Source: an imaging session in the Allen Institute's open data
# Brief and sustained responders among somatostatin-labelled neurons in mouse visual cortex

A mouse is running in short bursts in front of a blank grey screen. In its primary visual cortex, two neurons light up with almost every burst, while twelve neighbours carrying the same genetic label stay nearly silent. Then a film begins. The twelve become more active than at any time in the previous seventy minutes. At least one of the two loses its response to running, although the mouse runs on.

The same two cells stand apart in other ways. They answer a picture with a brief burst where the others keep going, they become active when a picture is left out during running, and they identify pictures better than any other pair. This document describes the two groups and what might separate them. It rests on fourteen cells in one session in one mouse, so it shows that such cells exist and says little about how common they are.

## The circuit and the experiment

Somatostatin (Sst) neurons are inhibitory cells that mostly target the dendrites of excitatory pyramidal neurons. Other work has shown that their input from pyramidal cells starts weak and strengthens with repeated spikes, so the inhibition they return comes late (Stachniak and colleagues, 2023). They also exchange inhibition with VIP interneurons, which are active during running and prefer weak stimuli where Sst cells prefer strong ones (Millman and colleagues, 2020). The textbook Sst cell is thus a delayed brake, applied when the surrounding cortex is strongly driven.

This Allen Institute session followed Sst-labelled cells 290 micrometres deep, around the bottom of layer 2/3, in a male mouse nearly six months old. The mouse had been trained to lick when a picture changed and had seen the same eight natural pictures in 28 earlier sessions. This was its first passive session, with the spout withdrawn and no reward. For an hour, pictures flashed for 250 ms with 500 ms of grey between them. The picture changed 356 times, and 206 flashes were left out. Five minutes of grey came before and after, followed by ten passes of a 30-second film. The mouse ran during 35% of flashes, in bouts that typically lasted about five seconds.

Activity was measured with the calcium indicator GCaMP6f and is given as percent change in fluorescence, which outlasts spikes and is not proportional to them. Silent cells may have gone undetected. A flash response is the rise above the level just before the flash. Ranges in brackets are 95% confidence intervals within this session.

## Twelve cells stay active throughout a picture, two respond only at its start

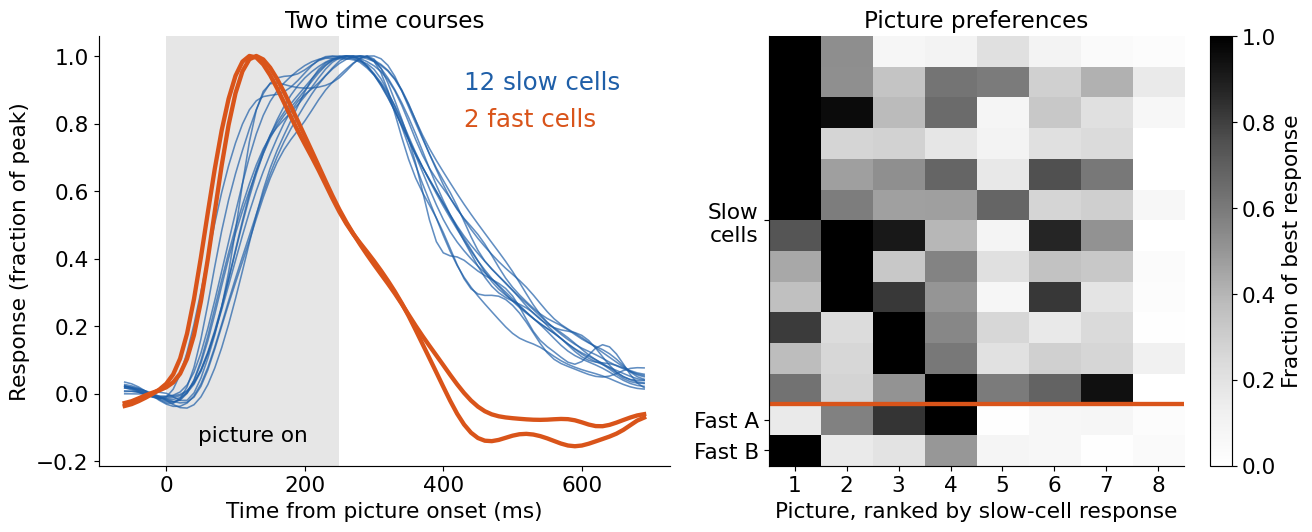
All fourteen cells responded to the flashes, with one of two time courses. The signal of twelve "slow" cells peaked 230 to 300 ms after the picture's onset, about when it disappeared. Two "fast" cells, A and B, peaked at 120 and 130 ms and then declined with the picture still on the screen. At 300 ms they were down to about 40% of their peak, while every slow cell was still at 94% or more. The groups differ more in persistence than in onset: the fast cells reached half their peak at 57 and 68 ms, the slow cells between 69 and 128 ms. Neither group gave a distinct second burst when the picture went off.

The slow cells' late peak mostly reflects accumulating calcium. Allowing for its decay, their activity was greatest at 80 to 150 ms and had typically eased to about two thirds of that by the picture's end. The fast cells' burst was over by then.

The division held during running and rest and in both halves of the hour. It also survived full subtraction of the surrounding glow, the neuropil. The fast cells lay far apart in the field and preferred different pictures, so they are not two parts of one neuron. "Fast" here describes the response, since spike shapes were not recorded.

The slow cells partly agreed about the pictures. Six preferred the same one, and nearly all responded least to the same one, which evoked about a tenth of the average response to the other seven, or a sixth after allowing for stray screen light. Across those seven their preferences were only loosely alike (mean correlation 0.2). Their broad, sustained responses fit cells that pool many local pyramidal neurons. The fast cells probably receive input that is strong at once and then fades, or is cut off by inhibition.

## A film drives the slow cells hard and quiets at least one fast cell

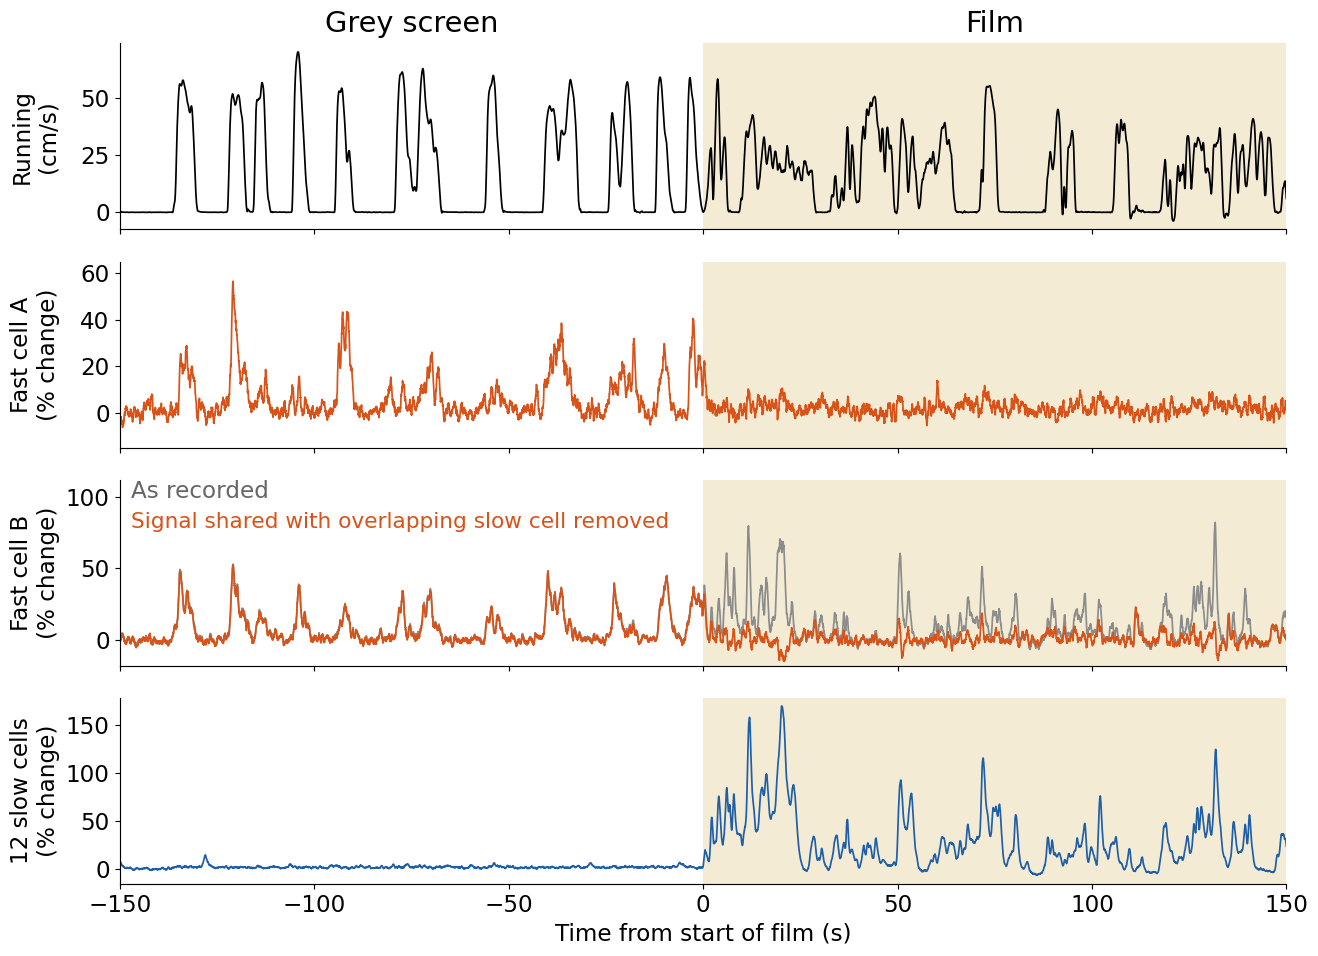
The familiar pictures used little of the slow cells' range. Their average signal stood 3.5% above the grey-screen level during the picture hour and 25% above it during the film, a sevenfold difference. Every slow cell gained at least threefold. The gaps between flashes are unlikely to be the whole reason, because the film's average was nearly four times the peak of an average flash response. The mouse was more aroused during the film, but a nearly fivefold difference remained when it was running with a similarly wide pupil in both conditions.

The slow cells followed the film's content, rising at the same moments on different passes (correlations of 0.69 to 0.92 between odd and even passes). The first pass was special. It drove them to 54%, against 22% for the other nine, and all twelve cells exceeded their later average. Two later passes with just as much running reached only 18% and 24%. After this one drop there was no further decline.

Fast cell A did the opposite. On the preceding grey screen it exceeded a 15% signal in 23 of 25 running bouts. It fell quiet about a second into the film and reached that level in none of the next 30 bouts. Those bouts were slower, but the loss held at equal speeds. Cell B is uncertain. Its trace stayed active during the film, but it overlaps a slow cell and closely copied that neighbour (correlation 0.92, against 0.15 on grey). With the shared signal removed, B was no more active during running than at rest. That would also remove any real activity the two had in common, so A is the only clean case.

Continuous, moving input should suit synapses that strengthen with use, which may explain the slow cells' surge. The film also differed from the pictures in content and presumably in familiarity, and this session cannot separate those causes.

## Running drives the fast cells but mainly amplifies the slow ones

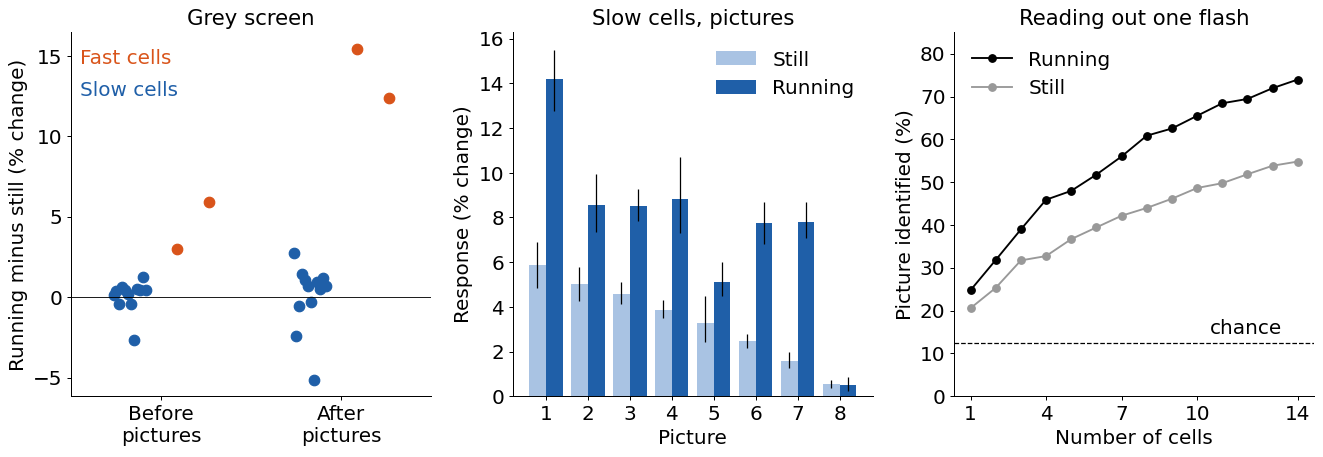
With nothing to look at, running raised the signals of cells A and B by 12 and 15 percentage points in the grey period after the pictures. The slow cells changed by 0.1 on average. Most rose slightly and two were clearly suppressed. Movement of the brain is an unlikely explanation for the fast cells' signal, since running also shifted the tissue during the film, when cell A stayed flat.

The drive from running was not fixed. In the grey period before the pictures it was only 6 and 3 points, and it was weaker then even at equal speeds. The pupil was about 20% wider during the later running, so arousal may set its strength. An after-effect of the hour of pictures is also possible.

Once pictures were present, running mattered greatly to the slow cells. Their flash response grew 2.3-fold (2.05 to 2.49), and that of the fast cells 1.8-fold. All fourteen cells increased. The slow cells' gain was still 2.1 between flashes with similar pupil size, gaze and time in the session, and about 1.9 between flashes with similar brain movement. Pupil size alone did little: in the resting mouse they responded by 3.6% with a small pupil and 3.7% with a large one. Fatigue did little either, with resting responses of 3.8% in the first quarter of the hour and 3.1% in the last.

The gain was uneven. Across the seven effective pictures it ranged from 1.6 to 5.0, and it was largest for two pictures that were weak at rest. The ineffective picture stayed ineffective, at 1% or less in both states. A threshold might explain this, with running lifting moderate inputs over it, but would not explain why the strongest picture gained more than several weaker ones.

Larger Sst responses during running are known from other work (Dipoppa and colleagues, 2018). They contradict the simplest scheme, in which running excites VIP cells and these silence Sst cells. The slow cells probably inherit their gain from more responsive pyramidal neurons. That study also found most Sst cells excited by running on a grey screen, whereas here only the fast pair was strongly excited.

## The fast cells are the best pair for identifying pictures

The fourteen cells together identified which of the eight pictures had been shown on 59% of single flashes, tested on stretches of the session not used to train the readout. Chance is 12.5%, and running, pupil, gaze and brain movement together gave only 13%. Accuracy was 74% during running and 55% at rest. One randomly chosen cell gave 25% and 21% respectively. Getting half the flashes right took about six cells during running and eleven at rest, and accuracy was still rising at fourteen.

The fast cells were the best of all 91 possible pairs, scoring 40% against 27% for a typical pair. At rest their flash responses equalled those of all twelve slow cells combined, at 41% each, although the twelve won by 58% to 40% when the signal lingering from earlier flashes also counted. Running lifted the slow group's score from flash responses to 65% and the fast pair's only to 43%. The likely reason is that the fast cells have large responses to different pictures in either state, whereas the slow cells have small, overlapping responses that need the gain from running to stand clear of noise. Some of that noise belongs to the microscope, so these counts probably understate what the spikes carry.

The neuropil alone scored 57%, but it largely mirrored the cell bodies and held some stray screen light, so it is no independent measure of the labelled fibres. The cell bodies still scored 55% with it fully subtracted. The cells also reported behaviour. Given one running flash and one resting flash, a single cell's signal level told which was which 73% of the time, four cells 84%, and all fourteen 92%.

## During running, the fast cells fill the gap left by a missing picture

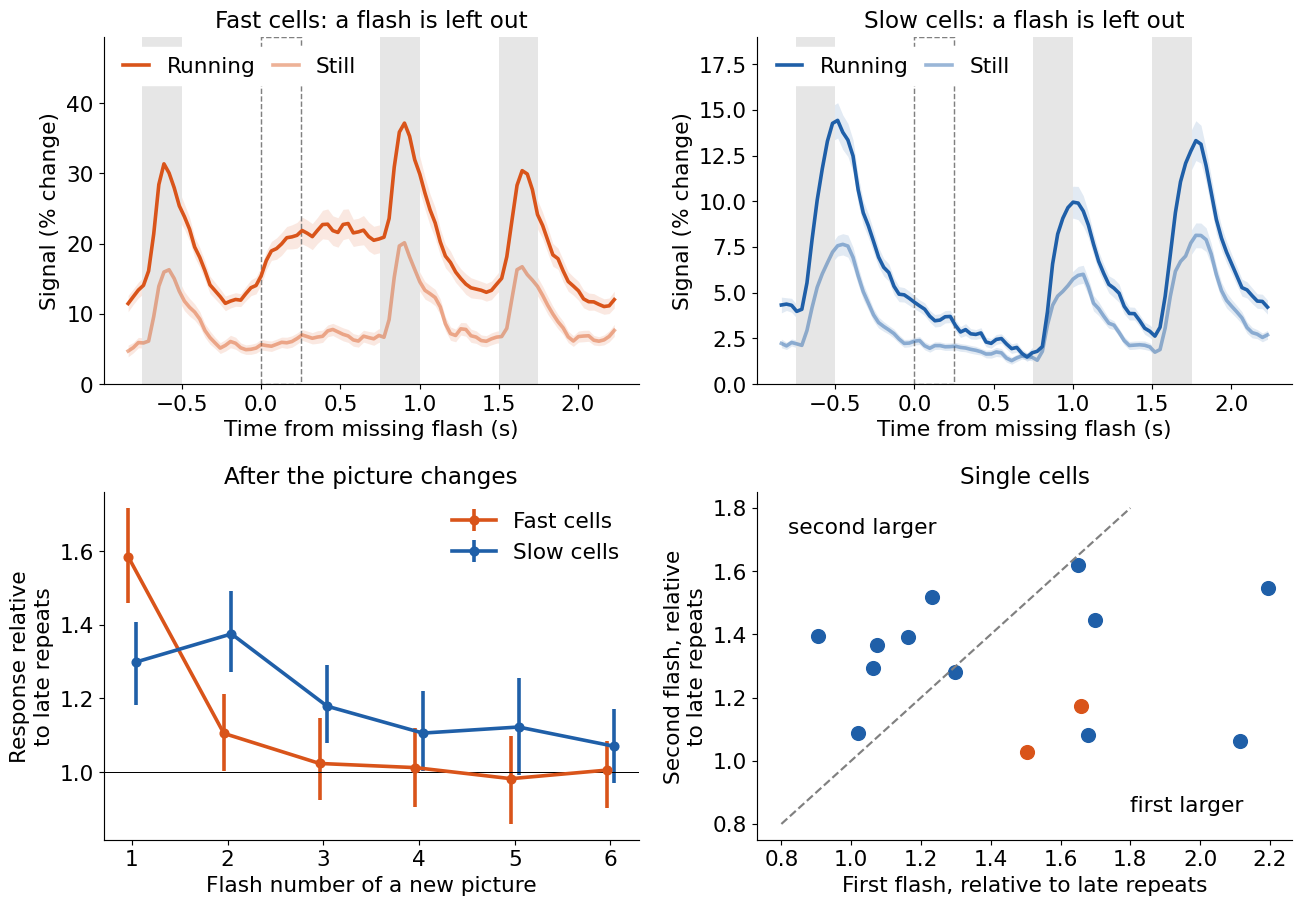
When a flash was left out, the slow cells went on decaying, and none rose. Both fast cells climbed. During running they gained 9.5 percentage points (5.9 to 13.3) over their trough after the previous picture, across 75 omissions. At rest they gained only 1.4 (0.1 to 2.6), across 116, and nothing reliable when the mouse was still throughout.

This looks like a signal that an expected picture has failed to arrive, but its timing argues otherwise. The climb began about 200 ms before the picture was due, and it began in ordinary gaps too, where the next flash cut it short. In an omission it levelled off a few hundred milliseconds after the due time. The simplest reading is that each picture excites the fast cells briefly and then suppresses them, and that a long gap lets their running-related activity return. Anticipation of the rhythm cannot be excluded, because the interval never varied.

Ramps through omissions are a known property of VIP cells in this task (Garrett and colleagues, 2020), which makes them unexpected under an Sst label. Electrical recordings likewise find that omission activity in visual cortex continues a ramp that started earlier (Nitzan and Buzsáki, 2025).

The gap changed the balance between the groups at the next picture. The fast cells reached about 1.2 times their level at the flash before the gap, and the slow cells three quarters of theirs. Much of this reflected where each group started, since the rise itself was on average close to normal in both.

## After a change, some slow cells save their largest response for the second flash

The cells registered changes of picture although nothing was at stake, and although neither running nor pupil size reacted reliably over the first two flashes. Compared with late repeats of the same picture in the same running state, the fast cells responded 1.59 times as strongly to the first flash (1.46 to 1.72), 1.11 times to the second and 1.02 times to the third. The slow cells gave 1.30 (1.18 to 1.41), then 1.38 (1.27 to 1.49), then 1.18. Their extra activity was therefore spread over roughly two seconds. Allowing for calcium left over from the previous flash makes the fast cells' decline much gentler, from 1.51 to 1.37. The slow cells then go from 1.27 to 1.43, a rise that disappears without their most responsive member.

The slow cells were not uniform in this. Two doubled their response on the first flash. Three were reliably larger on the second flash than on the first, however the leftover calcium was treated. The most responsive slow cell showed no increase at the change itself (0.90) and a clear one a flash later (1.39). The slow cells showed no fatigue from one picture to the next. Their response to a new picture was no smaller when the old one had driven them strongly (correlation 0.03).

Their decline over repeats is thus probably inherited from inputs that adapt to a particular picture. The delayed peak could arise if a new picture also recruits brief inhibition onto some Sst cells, or if their excitation builds from one flash to the next. Both ideas are guesses. A mixture of weakening and strengthening Sst cells has also been reported after increases in contrast (Heintz and colleagues, 2022).

## The slow cells do not seem to be what silences the fast ones

It is tempting to conclude that the slow cells inhibit the fast pair. The fast cells decline while the slow cells stay active within each flash, and recover as the slow cells fade in a gap. Cell A falls quiet when the film drives the slow cells hardest.

Yet the groups did not simply alternate. Through the picture hour both fast cells rose and fell with the slow group from second to second (correlations of 0.37 for A and 0.65 for B), partly because pictures and running drove them all. Three further observations go against direct inhibition. First, during running, flashes that drove the slow cells unusually well were not followed by deeper dips in the fast cells. The correlation was 0.02 for cell A and positive, 0.27, for cell B. Second, the picture that barely moved the slow cells still halved the fast cells' signal, from 13.5% to 7.0%. Third, the film contains a lull of about two seconds in which the slow cells fall silent, and cell A did not recover then, although only eight seconds of running fell within those lulls. Shared excitation could mask some inhibition, but the suppression more probably comes from cells that were not recorded, or from a withdrawal of excitation.

## What the two groups might be

The slow cells could be Martinotti cells, the classic dendrite-targeting Sst type. The identity of the fast pair is open. This mouse line also labels some fast-spiking parvalbumin cells, 6 to 10% of labelled neurons in most cortical layers and areas, though about 3% in layer 2/3 of visual cortex (Hu and colleagues, 2013). That would explain an early, brief response. A faster-spiking, non-Martinotti Sst type also exists. Both types are reported to be suppressed in alert, running mice (Bugeon and colleagues, 2022), the opposite of this pair, although running excites deeper parvalbumin cells (Dipoppa and colleagues, 2018). The pair's activity in gaps and during running recalls VIP cells, yet VIP cells are typically suppressed by familiar pictures, and these two were strongly excited. Only molecular or anatomical identification could decide.

Whatever their identity, an average over all fourteen cells would have blended two different signals. One lasts as long as a picture does and grows severalfold during a film. The other is brief, follows running when the screen is blank and, in at least one cell, all but vanishes during that film.

